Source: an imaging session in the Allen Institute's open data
# When one mouse settled into rest, the top of its visual cortex answered the same pictures with different cells

Forty-two minutes into an hour-long visual task, this mouse quit. It stopped earning water, stopped running and sat while its pupil narrowed. The same eight pictures kept flashing on the screen.

The usual expectation is that visual cortex turns down its volume at such a moment, and activity in primary visual cortex did roughly halve. Near the surface, however, one set of neurons fell almost silent while another, nearly silent until then, began to respond. The newcomers fired just after a picture vanished, and they fired more as it was repeated. When the mouse later ran again, still ignoring the task, the exchange largely reversed.

## The circuit and the experiment

Primary visual cortex (V1) receives the eye's signals through the thalamus, mainly in layer 4. Excitatory cells in layers 2 and 3, above it, combine that input with local inhibition, feedback from other areas and signals about arousal. They send the result to higher visual areas, including the neighbouring lateromedial area (LM). Running is known to strengthen their visual responses (Niell and Stryker, 2010).

The mouse was a four-month-old male whose excitatory neurons made the calcium indicator GCaMP6f. A two-photon microscope followed four depths in V1 and four in LM, each about 11 times a second. It captured 556 V1 cells and 257 LM cells, counting likely duplicates once. Here "upper" means 75 and 150 µm below the surface, roughly layer 2 and the top of layer 3. "Deep" means about 225 and 300 µm, roughly lower layer 3 and the border of layer 4. Activity means calcium events, an indirect measure that favours bursts of spikes and exaggerates ratios.

The mouse was head-fixed on a wheel. A natural picture appeared for 250 ms, followed by 500 ms of grey, and repeated until another replaced it. Licking after a change earned water. The pictures were familiar from 23 earlier sessions, and about 4% of flashes were omitted. Five minutes of grey screen came before and after the task, and a short film was repeated at the end.

While working, the mouse reported 110 of 184 changes and ran 87% of the time, typically at 32 cm/s. Its pupil was a third wider than at rest. After quitting it reported none of 105 changes. The cortex showed the standard response to a change: during running, a new picture evoked 2.5 times the activity of a repeated one in V1, and 2.9 times in LM. Responses reached half their height roughly 100 to 140 ms after the picture appeared.

## 1. Upper V1 has one set of cells for running and another for rest

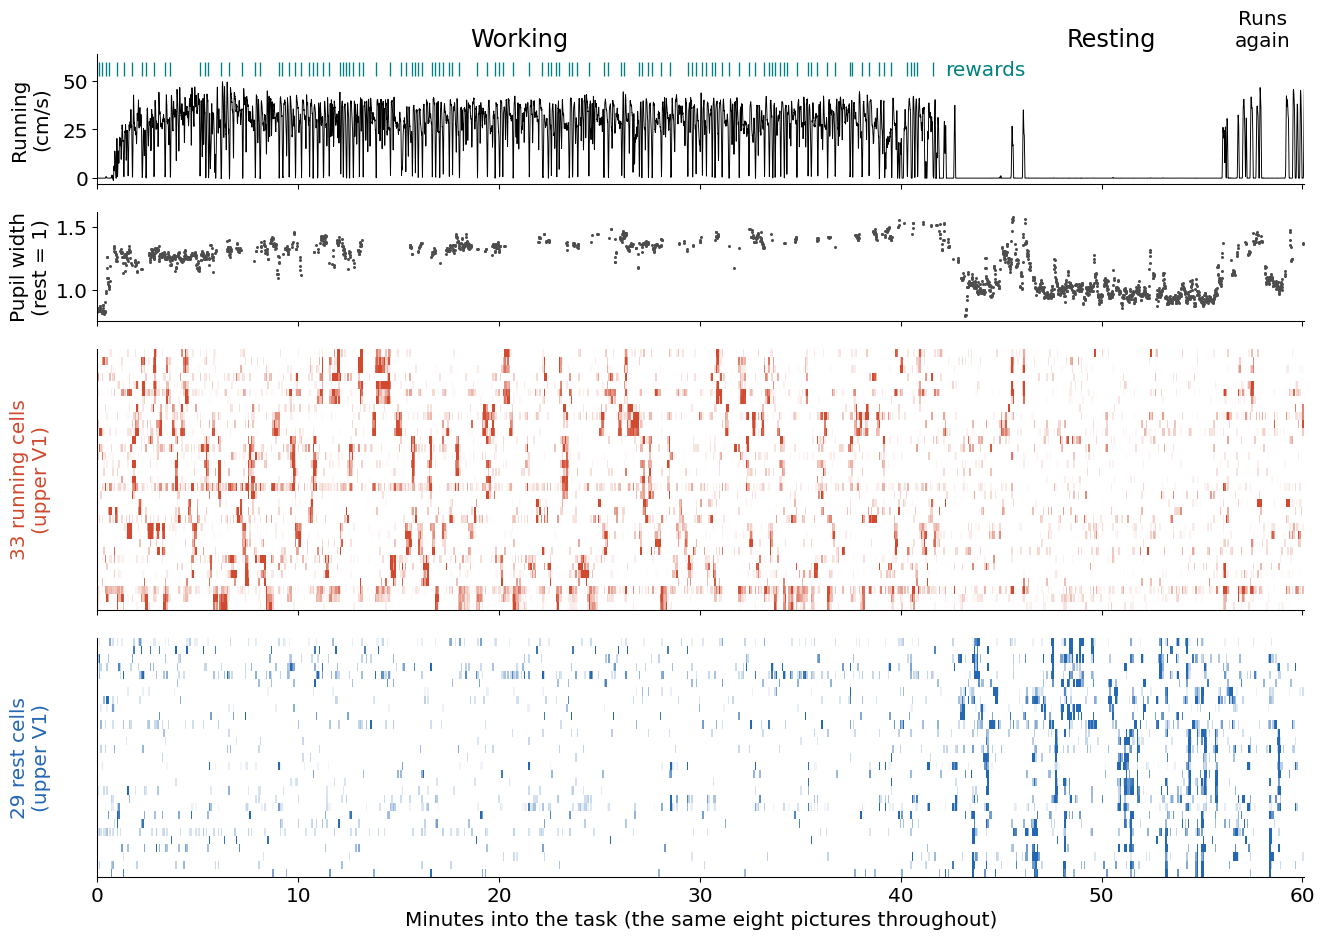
Each row in the coloured panels is one neuron, with darker colour for more activity. The rows are patchy because a cell fires mainly while its favoured picture is being repeated.

Across both areas, 64% of cells had a detectable preference among the pictures. A quarter, 207 cells, were strongly tuned, meaning that picture identity explained more than 5% of their flash-to-flash variation during running or rest. Of about 350 cells in upper V1, 83 were strongly tuned, and 33 of these gave a best response at least three times larger during running than at rest. Call these running cells. Another 29 did the opposite, and these are the rest cells. Only 21 worked comparably in both states.

The switch was close to all-or-none. On trials not used to sort them, typical cells of either kind kept only 3 to 6% of their response in the other state. Time alone did less. Counted the same way, 12 of 63 cells changed threefold between the two halves of the working period, against 62 of 83 between running and rest. Running cells did fade by about half while the mouse worked, but they dropped a further sevenfold when it quit.

The two kinds of cell were intermingled, with only a slight tendency for rest cells to cluster. Cells that stayed strongly tuned in both states, in any plane, mostly kept their favourite picture (63 of 74). So the state mainly decided which cells took part.

A uniform change in gain cannot raise one cell and silence its neighbour. Selective inhibition could. Running has been proposed to free excitatory cells by recruiting VIP interneurons, which inhibit other inhibitory cells (Fu and colleagues, 2014). But during visual stimulation, running also activates the somatostatin and parvalbumin interneurons that inhibit excitatory cells (Pakan and colleagues, 2016). A plausible guess is that rest cells receive an unusually large share of that extra inhibition. No interneurons were recorded here.

## 2. Rest cells thin out with depth, and only the deepest V1 cells keep their pattern

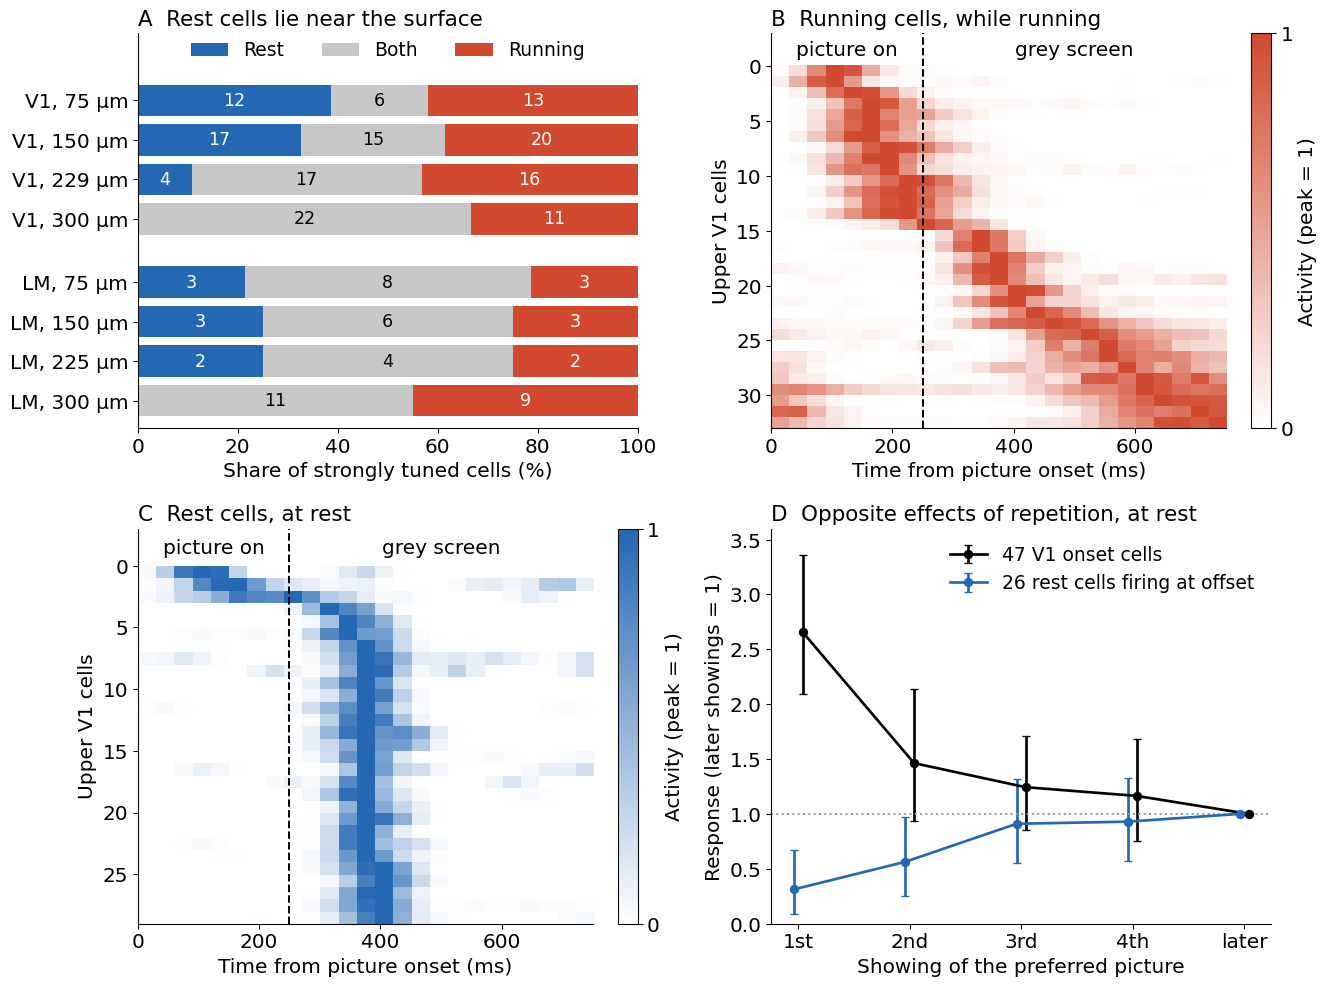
Rest cells made up 39% of strongly tuned V1 cells at 75 µm, 33% at 150 µm, 11% at 229 µm and none of 33 at 300 µm (panel A). Running cells made up 33 to 43% at every depth. Deep V1 therefore lost cells at rest and gained few, and its total activity fell to 47% of the running level. Even in upper V1 the rest cells did not make up the loss, and activity fell to 59%. LM had eight rest cells, about a quarter of its strongly tuned cells down to 225 µm, and again none at 300 µm.

The whole population, with no cells selected, showed a step with depth. At 75, 150 and 229 µm in V1, the pattern of picture preferences across cells correlated at only 0.18 to 0.26 between states, against 0.5 to 0.9 between separate trials in one state. At 300 µm it largely survived, correlating at 0.70 between states and 0.80 to 0.95 within them. The four LM depths gave 0.26 to 0.54 between states.

The resting cortex still knew what was on the screen. From a single flash, all the cells together identified the picture 99% of the time during running and 84% at rest, where chance is 12.5%. A readout fitted during running managed only 64% at rest. Deep V1 offered little protection from this loss: its running readout scored 53% at rest, against 48% for upper V1, perhaps because its resting responses were weak.

The deepest cells may be steadier because they sit closest to the thalamic input, which could fix what they respond to. Cells above them depend more on cortical input, and their dendrites are well placed to receive the feedback and arousal signals of layer 1. That explanation comes from general anatomy, and each depth was sampled in only one field.

## 3. Rest cells fire just after a picture ends, and repetition strengthens them

Running cells in upper V1 covered the whole flash cycle (panel B). Fifteen peaked during the picture, ten just after it and eight late in the grey gap. Rest cells were far more uniform (panel C). Of the 29, 26 fired in a brief burst that peaked about 115 ms after the picture disappeared.

The burst was selective for the picture just seen, and it did not occur when the flash was omitted. Nearly all rest cells favoured one of just four pictures, whereas the favourites of running cells spread over seven. Rest cells sharing a favourite tended to fire on the same flashes. Their fluctuations correlated at 0.24, compared with 0.10 among like-tuned onset cells during running.

The neuropil, the mesh of axons and dendrites between cell bodies, made the same shift. During running, upper V1 neuropil brightened by about 1.7% at picture onset and not at all at offset. At rest it brightened by about 0.6% at onset and 2% at offset. That step averaged 3.5% for the same four pictures and 0.8% for the others, and it appeared at about half the size in deep V1 and LM. The rest cells' own uncorrected signal jumped by about 25%, far too much to be stray light from their surroundings.

Repetition acted on these cells in the unexpected direction (panel D, with 95% intervals). At rest, V1 cells that fired at picture onset adapted as usual, responding 2.7 times more to the first showing than to the fifth and later ones. The offset burst of rest cells started at 0.31 of its later size, reached 0.56 on the second showing and 0.91 on the third. A rest cell fired on 10% of first showings of its picture and 26% of later ones. The pupil barely widened after these changes, so a brief awakening is an unlikely cause. The neuropil's offset step built up too, but 18 other V1 offset cells did not.

Even among later repeats of one picture, a stronger onset response in V1 was followed by a weaker burst (rank correlation −0.30). Onset activity may recruit inhibition that holds the burst down, so that the burst is released as the onset response adapts. Other work has found that V1 contains both depressing and sensitizing cells, set by different interneurons (Heintz and colleagues, 2022).

The burst could also be one beat of a rhythm. Visual stimuli can evoke oscillations of 3 to 5 Hz in mouse V1 (Einstein and colleagues, 2017), and familiar stimuli promote a similar rhythm (Gao and colleagues, 2021). At 4 Hz, a second beat would fall just where this burst does. Every picture lasted 250 ms, so this session cannot separate a true offset response from such an echo.

## 4. Running cells follow movement, while rest cells wait for calm

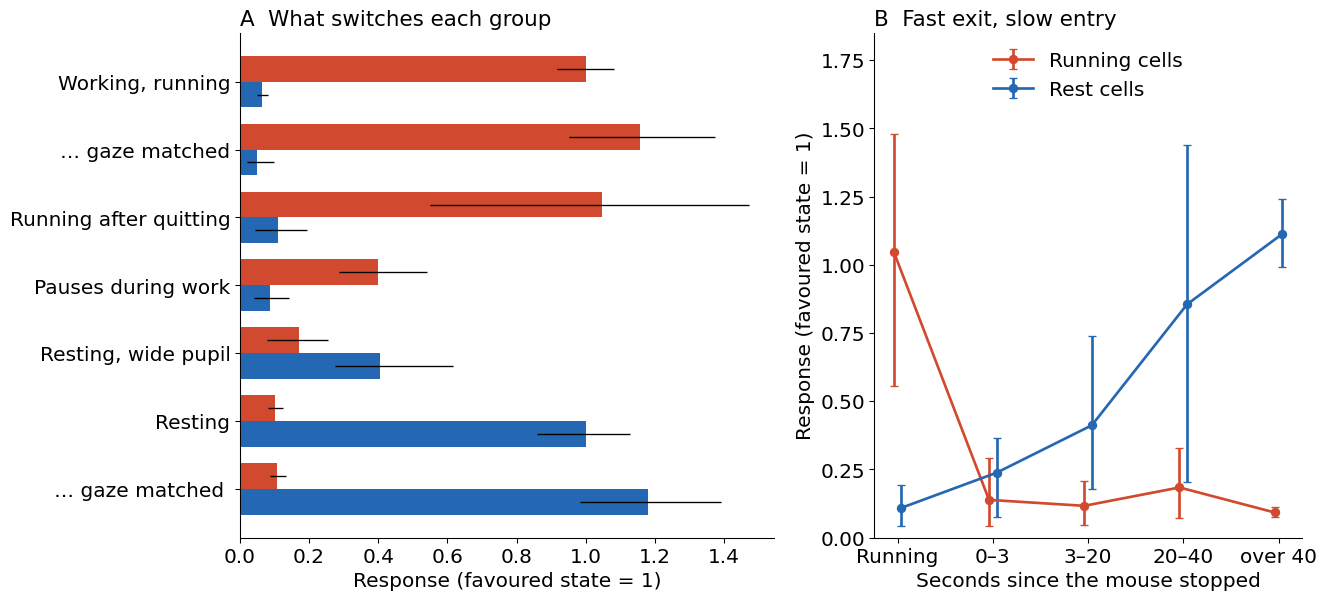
Quitting changed motivation, movement and arousal together, and it came late, when a recording may have drifted. The mouse helped to separate these. In the task's last four minutes it ran in short bouts totalling about 75 seconds, without a single lick.

During those bouts the running cells of upper V1 returned, as a group, to 105% of their working response, with a wide 95% interval of 55 to 147% (panel A). Rest cells dropped to 11% of their resting response. The neuropil went back to brightening at onset, and the all-cell readout fitted during work was again 98% correct. The running pattern therefore needed neither reward nor task performance, and slow drift cannot be the main cause of its loss. Recovery in upper V1 was uneven, though. Its own readout reached about 70%, against 91% during work. Of 17 running cells whose picture appeared often enough to judge, only seven came more than halfway back. Running cells in deep V1 and LM overshot, to about twice their working response.

Eye position also differed between states, which could have moved the pictures across receptive fields. But on flashes with matched gaze the exchange was just as complete: running cells gave 11% at rest, and rest cells gave 5% during running. Both groups typically kept their baseline brightness to within about 2%, which argues against cells moving out of focus.

The two groups kept different time (panel B). Running cells fell to 14% within three seconds of a stop. Rest cells reached only 24% in that time, 41% between 3 and 20 seconds, and full strength after about 40 seconds. In the short pauses of the working period, mostly spent drinking with a wide pupil, both groups were low: 40% for running cells and 9% for rest cells. When the resting mouse's pupil was more than 15% wider than usual, mostly soon after a run, rest cells fell to 40% while running cells stayed low.

So there seem to be two controls. A fast one tied to locomotion admits the running cells, and a slow one tied to falling arousal, or to the dimmer image behind a narrow pupil, admits the rest cells. One observation does not fit neatly. In the first 37 seconds of the task the mouse was also still, at first with a small pupil, yet rest cells reached only 17%. That stretch was short and included free rewards, but it leaves open that they also need satiety or long exposure to the pictures.

## 5. Cells that fire in omissions are continuing what they do in every gap

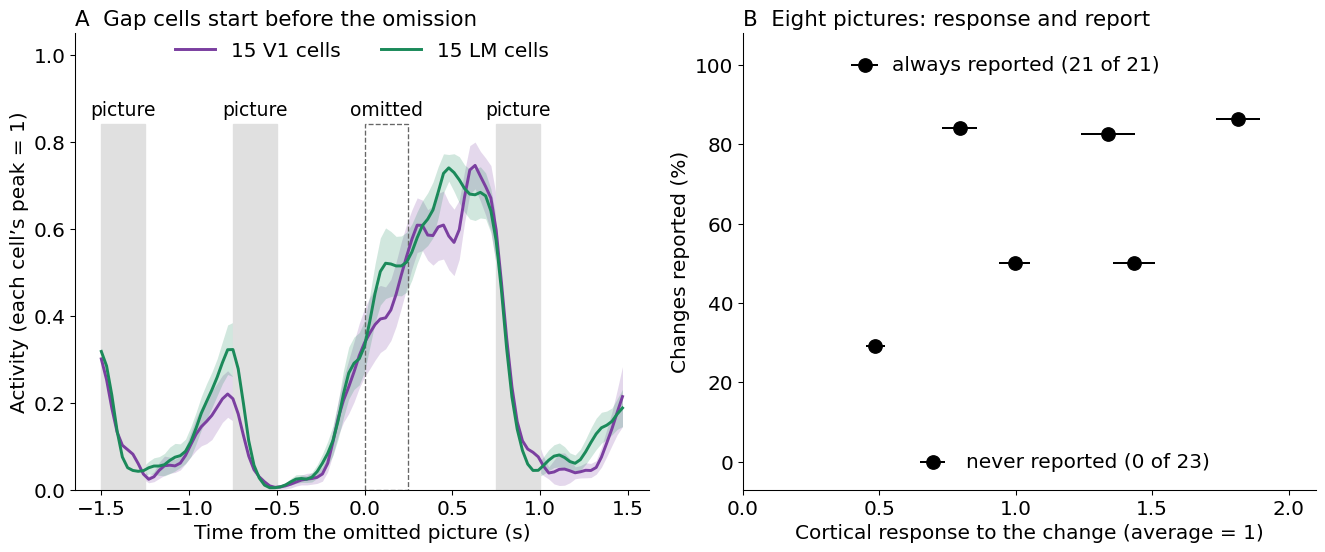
During running, 30 cells fired more when a picture was omitted than during the preceding flash, where about eight would be expected by chance. They were 2.7% of V1 cells and 5.8% of LM cells. They might seem to signal a broken expectation, but their activity began to rise about 200 ms before the missing picture was due (panel A). In 28 of the 30, activity also climbed during ordinary gaps. Each picture shut these cells off, and an omission let the climb continue.

Of the 30, 22 were also more active when the mouse ran in front of a long grey screen than during the task. The simplest account is that pictures inhibit these cells and grey releases them. Electrical recordings in the same task likewise found uninterrupted ramps in visual cortex (Nitzan and Buzsáki, 2025). Omissions did drive the typical cell to about twice its steady grey-screen level, so some rebound or anticipation may be added.

These cells also depended on state. At rest, their omission activity typically fell to about a tenth of its running value. Summed over all cells during running, an omission raised LM activity to 2.3 times that of a repeated flash, whereas V1 activity fell to 0.58. That contrast is fragile, because five cells supplied 79% of the LM total.

## 6. The cortex registered a picture that the mouse never reported

Even while working, the mouse treated the pictures very unequally. It reported all 21 changes to one picture and none of 23 changes to another, for which it ran on without braking.

The cortex had not missed the change. The ignored picture evoked about 2.5 times as much activity when new as when repeated. Activity in the first 280 ms identified the new picture correctly on all 74 missed changes. The picture that was always reported evoked the weakest summed response of the eight, and summed response size did not predict reporting (panel B; rank correlation 0.12).

The ratio of new to repeated response did better: 0.63 in the sum, which a few very active cells dominate, and 0.89 with cells weighted equally. On that weighting, the four best-reported pictures evoked 3.1 to 4.2 times their repeated response, and the other four 1.9 to 2.6 times. The link involves only eight pictures and vanished at rest, so it could reflect attention to those pictures rather than cause the reports. Why one picture was ignored entirely may depend on later circuits, or on parts of the visual field that these cells do not cover.

For a given picture, deep V1 cells responded 20 to 30% more on reported than on missed changes, before the first lick. Deep LM leaned the same way less reliably, and upper cells showed no clear difference. The deep difference could help cause the report, or it could reflect the mouse preparing to stop.

## 7. Without pictures, tuned cells keep only a faint trace of their partnerships

Rest cells were not simply neurons that fire whenever the mouse is idle. During about eight minutes of stillness before a grey screen, they produced 12% of their resting activity in the task. They needed both the state and the picture.

Spontaneous activity was weakly organised along the lines of evoked activity. V1 cells with similar picture preferences, more than 100 µm apart, correlated at 0.016 to 0.024 on the grey screen, against 0.009 for other pairs. This exceeded shuffled pairings, more clearly for preferences measured at rest than during running. Distance had an effect of similar size. Correlations fell from 0.017 within 50 µm to 0.009 beyond 200 µm, and were 0.005 between V1 and LM. Sparse connections or shared inputs among like-tuned cells would produce such a trace.

Cells indifferent to the eight pictures were often still visual. The closing film, watched without running, reliably drove roughly 40% of the cells that had no picture preference, about the same share as among the strongly tuned ones.

## What this session adds

In this one mouse, two largely separate groups of upper V1 cells answered the same pictures. During running, one group marked the pictures from their arrival through the following gap. In settled rest, another fired just after the end of four of them, most strongly once they had been repeated. Cells at 300 µm mostly just grew quieter. The evidence rests on one long rest and a few short returns to running, so its generality is unknown. If it holds, a superficial neuron that looks unresponsive in a running mouse may be sharply tuned in a resting one.

